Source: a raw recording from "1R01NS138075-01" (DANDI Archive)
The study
The authors image calcium activity of neurons in the anterior cingulate cortex of mice, and record behaviour, during five days of mirror exposure. They ask which neural circuit mechanisms underlie mirror-induced self-directed behaviour.

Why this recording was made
It is one of many sessions from several mice, not chosen for what it shows, so it may be uneventful. A freely moving adult C57BL/6J mouse carries a head-mounted one-photon Inscopix nVista miniature microscope. Neurons express GCaMP6f, which brightens as calcium rises. Left panel: fluorescence at one fixed contrast. Right panel: the same field as change from baseline, lightly smoothed, with diffuse background and each pixel's median in this clip subtracted (black -1.9, white +15.5 raw units, a narrow range). The clip is 59.45 s long, 171 frames about 0.35 s apart, each averaging 7 raw frames taken at about 20 per second, so faster changes are blurred. It starts about 35 min into a 40 min recording. No motion or bleaching correction was applied, so shifts of the tissue can leave edges or paired bright and dark marks on the right. Scale is not recorded; the picture may be rotated or mirrored. The file does not mark when the mouse faced the mirror, and behaviour is not shown.

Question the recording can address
Which spots in the field change in brightness during this minute, when, and are the changes separate or shared?

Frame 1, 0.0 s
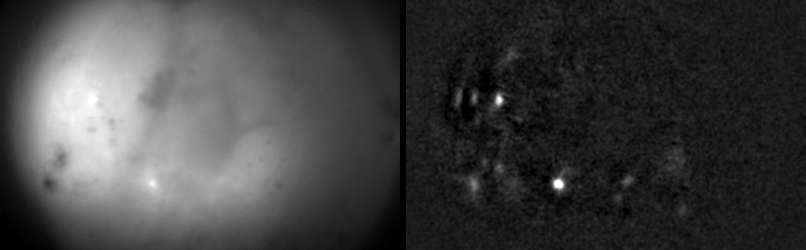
The anterior cingulate neurons here carry GCaMP6f, which reports spiking indirectly. Action potentials open voltage-gated calcium channels, calcium binds the sensor's calmodulin domain, and fluorescence rises within tens to hundreds of milliseconds. It then fades over roughly a second or less as calcium is pumped out and buffered, so bursts outlast their spikes. In other work, cingulate networks link bodily, social and affective signals to action, typically with sparse, changing groups of active cells. The recording asks whether such cells rise separately or together during this minute; without behaviour, it cannot tie them to the mirror.

At the start, a few neurons already hold calcium above their clip median. The strongest is a compact, soma-like spot that also stands out in the raw fluorescence, so it was probably firing just before or during this frame. A second compact cell lies in the brightest tissue, and several fainter, blurrier patches may be weaker or out-of-focus neurons. Their coincidence in one frame does not show shared input. The elongated bright and dark stripes beside the second cell could be slender neurons or dendrites next to quieter tissue; the field is displaced by only a tiny fraction of a soma width, and not in the direction in which the stripes alternate, so movement alone explains them poorly. The dark streaks and patches in the raw view are probably blood vessels absorbing light, and the broad glow mixes out-of-focus neuropil with uneven illumination.

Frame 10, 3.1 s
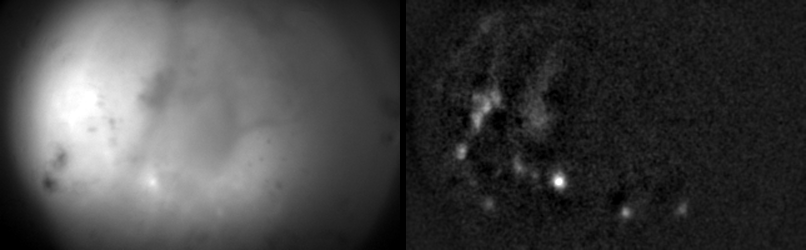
Activity passes between cells on different schedules rather than rising and falling together. The strongest signal never returns to baseline: it eases to about two thirds of its starting strength by 1 s, then largely recovers by 2.8 s. GCaMP6f should decay substantially over this time, so renewed firing probably keeps calcium high. Its centre also moves by about a third of a soma width while the rest of the field barely moves, so a second, overlapping neuron may supply the later rise. The second compact neuron fades over about two seconds, as expected if its firing has slowed and calcium is being cleared. Far from both, one small cell brightens by 2.1 s and is waning as another distant cell lights up at 3.1 s, which suggests separately timed bursts.

From 2.1 s, an elongated cluster grows within the brightest tissue, and at 2.4 s a thin process runs away from it, so at least one pyramidal neuron is probably bursting with calcium in its apical dendrite as well as its soma. A small spot beside the dark patches follows from 2.8 s. The field is almost still, so displacement explains little of either. The broad haze along the vessel is less certain and could be neuropil, out-of-focus cells or a slight focus change.

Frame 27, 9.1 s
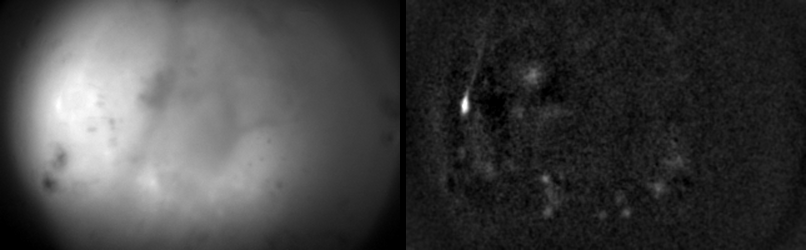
Activity moves on to other neurons, and the cell that dominated earlier falls quiet. Its signal drops by 4.2 s and is below its clip median by 8.0 s. As it fades, a broad, two-lobed patch glows beside it from about 4.9 to 5.9 s, probably out-of-focus neighbours, and by 8.0 s a compact spot shines on its other side. Distant cells hold their positions, so these are probably neighbouring neurons rather than a shift of the first.

The distant neurons overlap but keep separate schedules. One peaks near 4.2 s and fades. Another dips, then stays bright from 5.2 to 7.0 s, too long for one brief burst, so it probably fired repeatedly. Two others brighten around 7 s and then wane.

In the brightest tissue, one cell flares at 5.2 and 7.0 s, then most strongly at 9.1 s, when a thin process tapers away from it. This is probably a pyramidal neuron, with calcium raised in its soma and apical dendrite by strong firing. The nearby cluster disperses by 8.0 s amid stripes that suggest movement, though a small cell below it stays bright from about 3 to 7 s at a fixed place, so part of the earlier activity was real.

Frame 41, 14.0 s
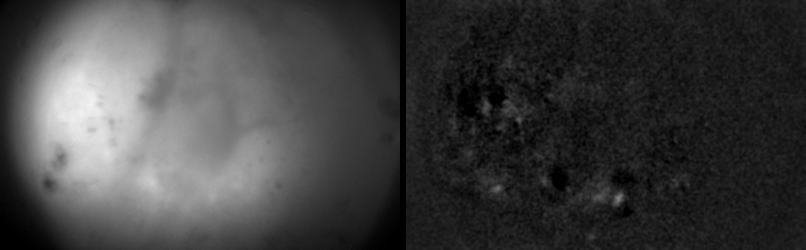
Neighbouring neurons in the brightest tissue take turns being active, then go quiet. The cell that flared at 9.1 s fades by 9.8 s as two others rise within about a soma's reach of it. By 11.5 s the strongest signal is in one of these, while an elongated cell on the other side of the first is also bright. These cells hold separate positions, so movement alone is unlikely. Their thin processes run roughly parallel, which supports the earlier reading of pyramidal neurons with apical dendrites; in other work on mouse cingulate cortex, the apical dendrites of these cells all point toward the midline [PMC5919951]. Overlapping but staggered peaks could reflect shared input or local excitation; the frames cannot say which.

Both cells decline over the next 2 s, consistent with calcium clearance as firing slows. Farther along, a compact neuron peaks at 11.5 s, decays within about 1.5 s and flares again at 13.6 s, so it fires at least two separate bursts. Rounded, soma-sized spots now sit below their clip median, one of them where the dominant neuron of the first seconds lay. These are probably often-active neurons in a pause, not inhibition imaged directly, although displacement could contribute where bright and dark are paired.

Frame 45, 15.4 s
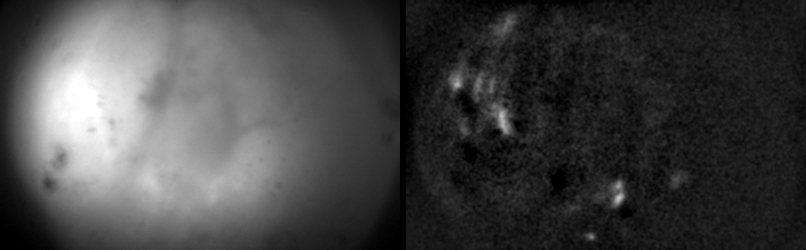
Several neurons become active again within about a second of one another, ending the lull, though their onsets are staggered. In the brightest tissue, an elongated cell starts rising at 14.3 s and strengthens through 15.0 s. A small neighbour appears at 14.7 s, then a rounder one at 15.0 s, with a weaker spot below it. GCaMP6f rises fast enough for these steps to reflect separate bursts, and several cells still bright at 15.4 s suggest continued firing or calcium not yet cleared. One adjacent soma-sized spot stays below its median, so the rise is selective.

Far away, a small neuron climbs from 14.3 s to a short peak by 15.0 s. Farther along, a close pair of neurons brightens sharply only at 15.4 s, as a more distant cell strengthens. This clustering is compatible with shared drive, but fine stripes beside the elongated cell and a shifting vessel-side haze point to tissue movement, which could sharpen or exaggerate the apparent synchrony.

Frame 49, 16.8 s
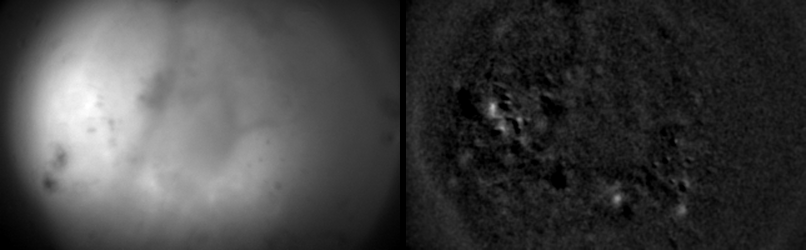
The shared rise breaks up as most of the active neurons quiet at different times. In the close pair farther along, one member fades first, while the other peaks at 15.7 s and declines to 16.8 s. That is the fast rise and roughly one-second decay expected when a burst ends and calcium is cleared. In the brightest tissue, the rounder neuron and its neighbour's thin process, clearest at 15.7 s, both fade by 16.8 s. The process supports the earlier dendrite reading.

The elongated cell dims as a compact spot beside it strengthens from 16.1 to 16.8 s, possibly a neighbour starting to fire. However, paired bright and dark marks multiply there and across the distant tissue, where the raw view shows small dark specks. The brain has probably shifted slightly under the lens, so this spot is only tentative activity. A faint distant spot at 16.8 s is more convincing: it sits exactly where a small neuron flared at 2 to 4 s, so that cell has probably fired again. Two soma-sized areas stay below their medians.

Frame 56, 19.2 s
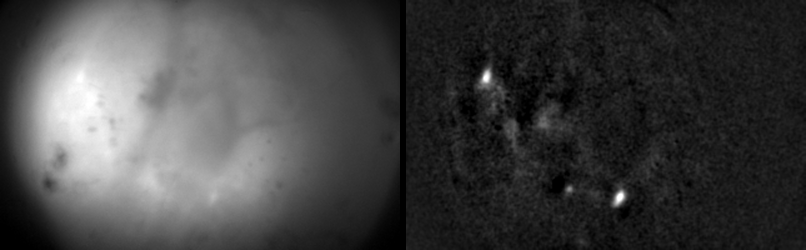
Three neurons take the lead in turn as the lull gives way to new bursts. Beside the vessel, a rounded cell rises from 17.1 s, stays bright to 18.2 s and fades into haze by 19.2 s, as expected when a short run of firing stops and calcium is cleared; its blurred outline suggests it lies out of focus. In the close pair farther along, calcium falls until 18.2 s, then one member climbs steeply to 19.2 s. A compact neuron at the edge of the brightest tissue follows from 18.9 s. Both now stand out in the raw fluorescence, so strong firing is more likely than displacement. Their overlapping rises could reflect shared input, but the onsets differ.

The paired marks largely clear by 18.5 s, probably as the tissue settles back. The tentative compact spot of 16.8 s outlasts most of them before fading, making real activity likelier. An elongated patch and a small spot beside a cell still below its median brighten around 18.9 s, but stripes return then, so these are less certain.

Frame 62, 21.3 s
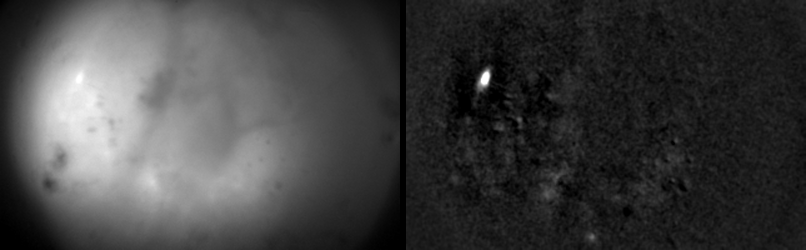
One neuron fires ever more strongly while its companions in the burst fall silent. The compact cell at the edge of the brightest tissue keeps gaining calcium, nearly doubling its raw signal between 19.2 and 21.3 s, with a faint process above it at 19.6 s. GCaMP6f should fade substantially over two seconds, so sustained or accelerating spiking probably drives this climb. Meanwhile, the lead cell of the close pair decays steadily and is almost gone by 21.0 s, consistent with calcium clearance after its burst. A neighbour peaks as it declines, near 19.9 s, then also fades, so their activity overlaps without being synchronous.

Beside the soma-sized area below its median, a blurrier neuron rises from 19.9 s, peaks around 20.3 s and wanes. That dark area, where the dominant neuron of the first seconds lay, shrinks by 21.0 s and returns near its median by 21.3 s, supporting the earlier idea of an often-active neuron resuming after a pause. Paired marks at 21.3 s indicate movement, but the recovery began before them. A small distant spot appearing at 21.0 s persists and is probably another weak burst.

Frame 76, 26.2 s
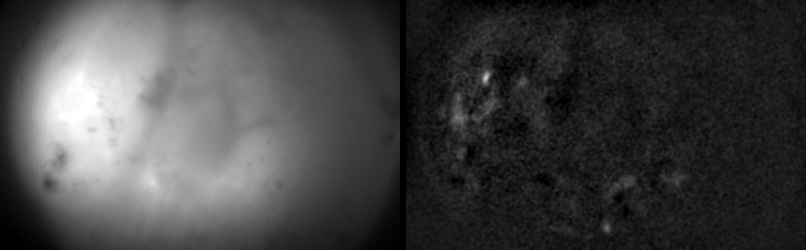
Several well-separated neurons fire almost together, then fall silent at different rates. By 22.0 s, two compact cells far from the persistently active neuron have brightened strongly, with a weaker one nearby and a faint fourth farther off. The brightest is at the site that was below its median a second earlier, where the first seconds' dominant neuron lay, so an often-active cell has probably ended its pause. It stands out in the raw fluorescence, and none of the four has a matching dark partner, so movement is unlikely to explain the main rises. Even so, this many onsets within a second is no more than chance would give at the rates these neurons fire, so it is weak evidence for shared drive.

The second-brightest cell is nearly gone by 24.5 s, consistent with calcium clearance. The brightest dims by 23.8 s, regains a little at 24.5 s, probably through brief renewed firing, and is gone by 26.2 s. The persistent neuron falls to about half its peak by 22.7 s, holds that level to 25.5 s, then drops again, so its firing probably slowed to a lower steady rate before weakening.

In the brightest tissue, blurred cells take turns from 23.1 s. One around 25.5 s has a tapering process, probably a dendrite. Their soft outlines suggest out-of-focus neurons, though displacement may contribute.

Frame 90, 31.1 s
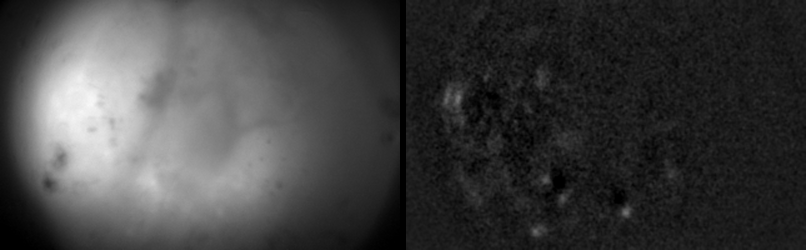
Activity moves from the brightest tissue to separate compact neurons near the lower vessel and beyond. In the brightest tissue, the long-active neuron keeps about a third of its peak signal from 26.2 to 28.7 s, probably through sparser repeated spiking, then weakens and is lost by about 30 s. An elongated neighbour is strong at 28.0 and 28.7 s, so their active periods overlap but start at different times. Farther along, one cell flares only around 26.9 s, consistent with a short burst.

The lowest compact neuron is bright by 28.7 s and remains raised to 31.1 s, which suggests continued firing. Another, beside a soma-sized area below its median, peaks at 29.4 s and decays over about two seconds. That area stays dark as its neighbour fades, so displacement alone is unlikely to explain the pair. A third, on the other side of that area, flares briefly at 30.8 s, and a fourth farther along strengthens by 31.1 s, keeping the sequence staggered.

A long, curved process appears at 29.4 s amid a mesh of streaks and is gone by 30.4 s. The field hardly moves at that moment, so an active dendrite is likelier than displacement, although a small focus change could also bring it into view.

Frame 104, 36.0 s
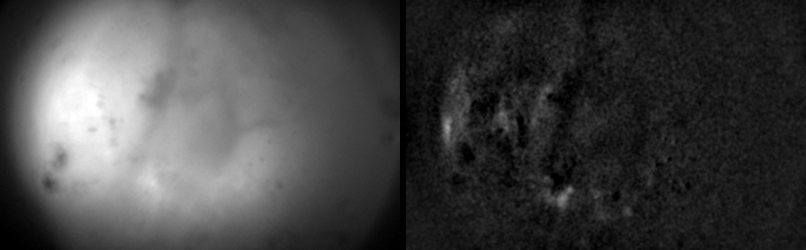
Several neurons in the brightest tissue fire in an overlapping burst, with each cell keeping its own time course. By 32.9 s, a rounded cell and two elongated neighbours are bright. The rounded one is almost gone by 33.6 s, consistent with a short burst and calcium clearance, while another peaks just above it: the cell that flared at 9.1 s. One elongated cell bursts by 32.5 s, dips, then peaks again at 34.3 s, and the other stays bright to 35.3 s, so repeated spiking probably sustains both. Thin, roughly parallel processes rise from the cluster, probably apical dendrites; by 33.9 s one retraces the line seen above the re-activated cell at 9.1 s, as expected if soma and process belong to one neuron. The dark patch between these cells could be a pause, displacement or background subtraction.

Near the lower vessel, a compact spot appears by 32.9 s on the rim of the soma-sized area below its median and fades by 34.6 s. Part of that area stays dark beside it, so this is probably a small overlapping neighbour rather than the pausing cell itself. A second compact neuron farther along is bright from about 31.8 to 34 s, starting a second earlier, so the overlap says little about shared drive.

By 36.0 s, haze suggests a small shift or focus change, but the new patch near the lower vessel is too local to be explained by it and is probably a burst beginning.

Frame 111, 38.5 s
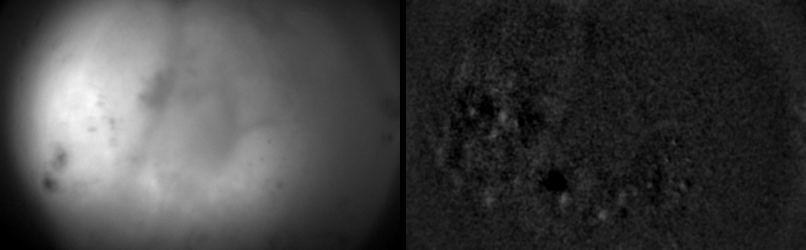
A neuron near the lower vessel fires a strong burst and then falls quiet, while its neighbour stays silent. The compact cell jumps from a diffuse patch at 36.0 s to its peak at 36.4 s, then fades to a trace by 38.5 s. This fast rise and slower fall fit a burst followed by calcium clearance, perhaps with a few later spikes. The adjacent soma-sized area drops below its median and stays there as the cell fades. Displacement or background subtraction of a bright neighbour should have weakened with it, so a pause in an often-active neuron is likelier.

Farther along, two small neurons take over weakly and in sequence: one is brighter at 37.8 s, the other by 38.5 s. In the brightest tissue, the elongated signal at its edge fades, and a broad haze comes and goes around 37.1 s, more likely movement or neuropil than a cell burst.

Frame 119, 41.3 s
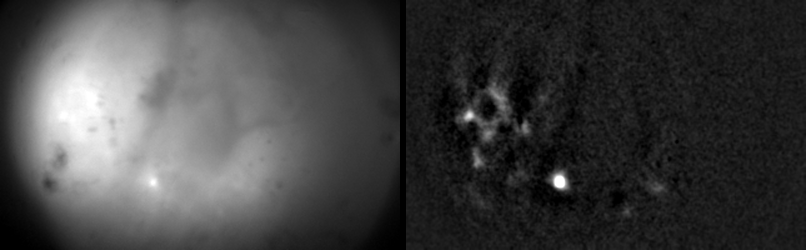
An often-active neuron near the lower vessel ends its pause with the strongest sustained activity of this interval. Its soma-sized area is still well below its median at 38.8 s, shines by 39.5 s, and stays near maximal from 40.2 to 41.3 s. It also stands out in the raw fluorescence, so continued spiking is far likelier than displacement, and the earlier pause-and-resume reading gains strong support.

In the brightest tissue, a rounded cell and a smaller one below it rise at nearly the same time, suggesting but not proving shared drive. A curved process runs up from the smaller cell at 39.9 s and fades by 40.2 s. It is probably that neuron's apical dendrite, carrying calcium during a burst.

By 40.9 s those signals give way to a mesh surrounding a dark, soma-sized gap. Neighbouring cells or neuropil around a silent neuron could produce this, but tissue movement could too. The compact spot at its edge, stronger at 41.3 s, is likelier to be a real burst.

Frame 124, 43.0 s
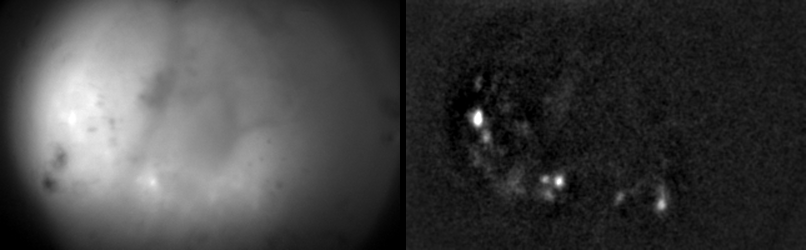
Activity passes between neighbouring neurons as the strongly firing cell near the lower vessel winds down. That cell declines from 41.3 s, has lost about a third of its signal by 42.0 s and well over half by 43.0 s, though it still stands out, so its firing has probably slowed to a few spikes while calcium clears. A separate neuron beside it starts at 41.6 s, peaks around 42.0 to 42.3 s and wanes, and a third patch appears below them at 43.0 s. These staggered onsets could reflect shared drive, but they are not synchronous.

In the brightest tissue, the mesh around the dark gap dissolves by 42.0 s with no compact cell left in its place, making movement or neuropil likelier than several somata bursting. The compact edge spot also fades. A distinct neuron next to it climbs from 42.3 s to a strong peak at 43.0 s, visible in raw fluorescence, while the cell below holds a moderate signal.

Farther along, a soma-sized area below its median brightens by 42.3 s, probably another often-active neuron resuming. As it fades, a neighbour flares at 43.0 s with a faint process, possibly a dendrite.

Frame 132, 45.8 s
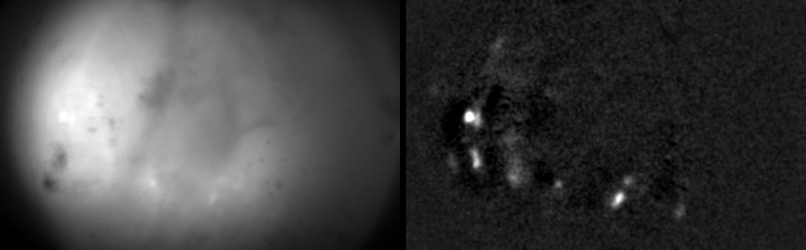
One neuron in the brightest tissue hands over to a close neighbour. The cell that peaked around 43.0 to 43.7 s is joined by a second, resolved spot at 44.1 s, then shrinks to a dim shoulder. The newcomer peaks at 44.4 to 44.8 s and still holds about two thirds of that at 45.8 s. Paired marks show that the tissue moves from 44.1 s, but a simple shift would carry one spot along rather than show two at once. The newcomer probably keeps spiking at a lower rate. Below them, a blurred signal sharpens into an elongated neuron by 44.8 s and persists, though refocusing may contribute.

Near the lower vessel, the long-active signal decays to a trace over nearly three seconds, suggesting tapering firing. Its centre drifts by about a third of a soma width, more than the tissue moves, so a small overlapping neighbour may supply the last part. The farther neuron that flared at 43.0 s fades within about a second, as after a short burst. By 45.5 s its weakly active neighbour fires again, with a smaller cell beside it; by 45.8 s it stands out in raw fluorescence. The soft patch toward the brightest tissue could be an out-of-focus neuron or neuropil.

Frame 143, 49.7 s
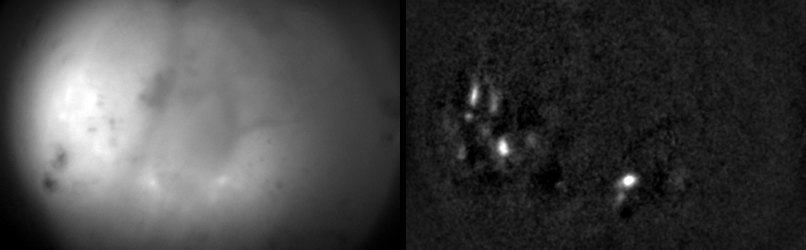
Sustained firing in the brightest tissue winds down, and other neurons take over. The newcomer holds a little over half of its peak signal from 46 to 48.6 s, then falls to about a quarter by 49.7 s, so its spiking probably continued at a lower rate for two to three seconds before tapering. A tapering process above it at 46.5 s is probably its apical dendrite. The compact spot left there at 47.2 s could instead be another neuron. A small cell below flares at 46.5 s and fades within about a second, while the elongated neuron declines slowly.

Near the lower vessel, a compact neuron climbs from a trace at 45.8 s to a peak around 47.2 s, visible in raw fluorescence, then decays as after a burst. Farther along, the cell active at 45.8 s is nearly silent by 47.2 s. Its smaller neighbour returns by 48.3 s and climbs to a strong peak at 49.3 s, a staggered handover.

Paired marks at 48.3 and 49.0 s indicate movement, but they largely clear as a rounded neuron and an elongated one strengthen. Both begin rising around 49.0 s and are bright by 49.7 s, making near-simultaneous bursts plausible.

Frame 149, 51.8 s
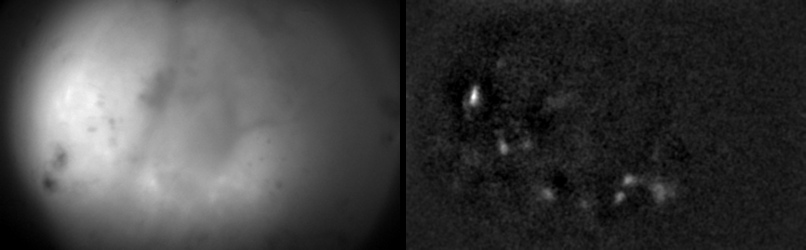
The two neurons that rose together in the brightest tissue now diverge, so any shared drive did not keep them active together. The rounded cell peaks at 50.0 s, then decays to a weak spot by 51.8 s, consistent with ended or tapering firing and calcium clearance. The elongated cell strengthens to a peak at 50.7 to 51.1 s and still holds about three quarters of it at 51.8 s, longer than a single brief burst should last, so it probably keeps spiking. A small neighbour of the rounded cell rises weakly around 51.1 to 51.4 s as that cell fades.

Farther along, the strong neuron declines while its close partner flares at 50.0 s, peaks around 50.4 s and then fades. Both stay resolved, and the flare begins before the paired marks of 50.4 s, so this is a handover rather than a shift. A diffuse patch beyond them grows by 51.8 s, perhaps an out-of-focus neuron. Near the lower vessel, a compact spot appears at 51.8 s beside a soma-sized area still below its median, probably a weak burst next to a pausing cell.

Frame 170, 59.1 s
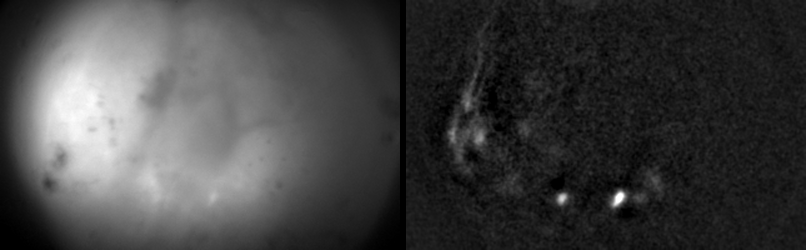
Neighbouring neurons keep trading activity to the end of the clip. In the brightest tissue, the elongated cell fades by 53.2 s, and at 54.2 s a brighter neighbour appears beside its faint remnant. Both are resolved, so this is a handover rather than a simple shift. The newcomer is the cell that flared at 9.1 s, and its thin process follows the same line again, which strongly favours one pyramidal neuron seen with its apical dendrite; it probably spikes through 55.3 s. A compact neuron below flares at 53.2 s, visible in raw fluorescence, and has lost more than half its signal a second later, as after a short burst.

Near the lower vessel, a spot brightens by 54.2 s and fades by 57 s almost half a soma width from the centre of the pausing area, and the dark area is back beside it at 57.7 s, so this is probably an overlapping neighbour rather than the pausing cell. At 58.1 s the separate neuron that burst at 36.4 s fires strongly again. Farther along, a cell below its median from 54.2 to 56.7 s recovers and is intensely bright at 59.1 s, also in raw fluorescence, another often-active neuron resuming. The long streaks in the brightest tissue at 59.1 s are probably dendrites, as the field moves little then, though defocus may contribute. Overall, the clip shows mostly staggered activity, with occasional overlap.

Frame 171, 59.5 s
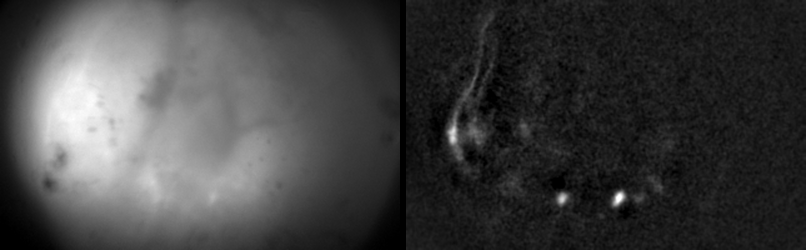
An elongated neuron at the outer edge of the brightest tissue probably begins a burst as the clip ends, with calcium raised along its apical dendrite as well as its soma. Its body brightens clearly within one frame, and a continuous, curved process now runs from it far up the tissue, with a fainter, roughly parallel one beside it. The upper stretch follows nearly the same line as the process above the neighbour that fired at 54.2 s, so dendrites of several cells probably run together there. Spikes travelling back into the dendrite, or dendritic calcium entry, could produce the signal, but this sampling cannot separate them. The rounded neighbour weakens and blurs as the processes sharpen, so a focus shift may exaggerate both changes.

The compact neuron near the lower vessel holds its calcium. The stronger cell farther along dims slightly and is less distinct in raw fluorescence, perhaps early clearance, though the dark mark beside it hints at displacement. These neurons are active together at the end, but one overlap does not establish shared drive.

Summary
Spiking lets calcium into these cingulate neurons and GCaMP6f brightens; pumping and buffering then dim it, so each signal outlasts its spikes. Through the minute, small, changing groups of neurons fired while most of the field stayed quiet. The strongest neuron at 0.0 s fell below its median by 8.0 s. Cells in the brightest tissue then took turns (9.1–11.5 s), and after a lull several rose with staggered onsets (14.3–15.7 s). One compact neuron gained calcium from 18.9 to 21.3 s and held about half its peak to 25.5 s, probably through repeated spiking. Separated cells brightened together by 22.0 s, the brightest at the site of the first dominant neuron. A group in the brightest tissue overlapped at 32.9–35.3 s. Near the lower vessel, that same site went from below median at 38.8 s to near maximal at 40.2–41.3 s. Close neighbours exchanged activity around 44 and 50 s. At 59.5 s an elongated neuron and probable dendrites were bright alongside two compact cells farther along.

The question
Largely answered for where and when; partly for shared activity. Compact spots in the brightest tissue, near the lower vessel and farther along change brightness repeatedly. Most changes are separate or staggered: compare the different active sets at 0.0, 31.1 and 45.8 s, and the resolved handover at 44.1–44.8 s. Typically only about 2 of 42 distinct spots are above half their own maximum at once, and never more than 6. Near-coincident rises occur by 22.0 s and from 49.0 s, but onsets cluster no more than when each spot's timing is shifted at random; a joint burst of about 10 spots would have been noticed, smaller groups would not. Paired marks at 16.8 s and the mesh at 40.9 s show that uncorrected movement can mimic or exaggerate synchrony. Without behaviour or mirror timing, no change can be linked to self-directed behaviour.

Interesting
1. Some soma-sized areas alternate between below median and bright (20.3–22.0, 38.8–41.3 and, farther along, 56.7–59.1 s). They could be often-active neurons that pause. I am fairly confident for these, as bright and dark share one centre and the field moves little. Near the lower vessel, though, other spots (32.9 and 54.2 s) sit off that centre, so two or three overlapping neurons may share the site. Motion correction, cell extraction and a baseline from the full 40 min would test this.

2. Adjacent neurons hand over activity (44.1–45.8, 48.3–51.8 s). This could reflect local competition, sequential input or chance. I am confident of the handovers, but across the clip close neighbours are not more anticorrelated than chance, so competition has no clear support here. Lagged correlations over the full session would give more power; silencing local interneurons would test competition.

3. Thin, roughly parallel processes brighten with elongated cells. One neuron shows the same process along the same line at 9.1, 33.9 and 54.6 s, and a longer one appears at 59.5 s. They are probably apical dendrites carrying calcium with somatic bursts, and in other work cingulate apical dendrites all point toward the midline [PMC5919951]. I am fairly confident for the repeated one; elsewhere focus shifts and bundled dendrites may confuse which process belongs to which soma. Sparse labelling with fast two-photon imaging of soma and dendrite would show this and which part leads.

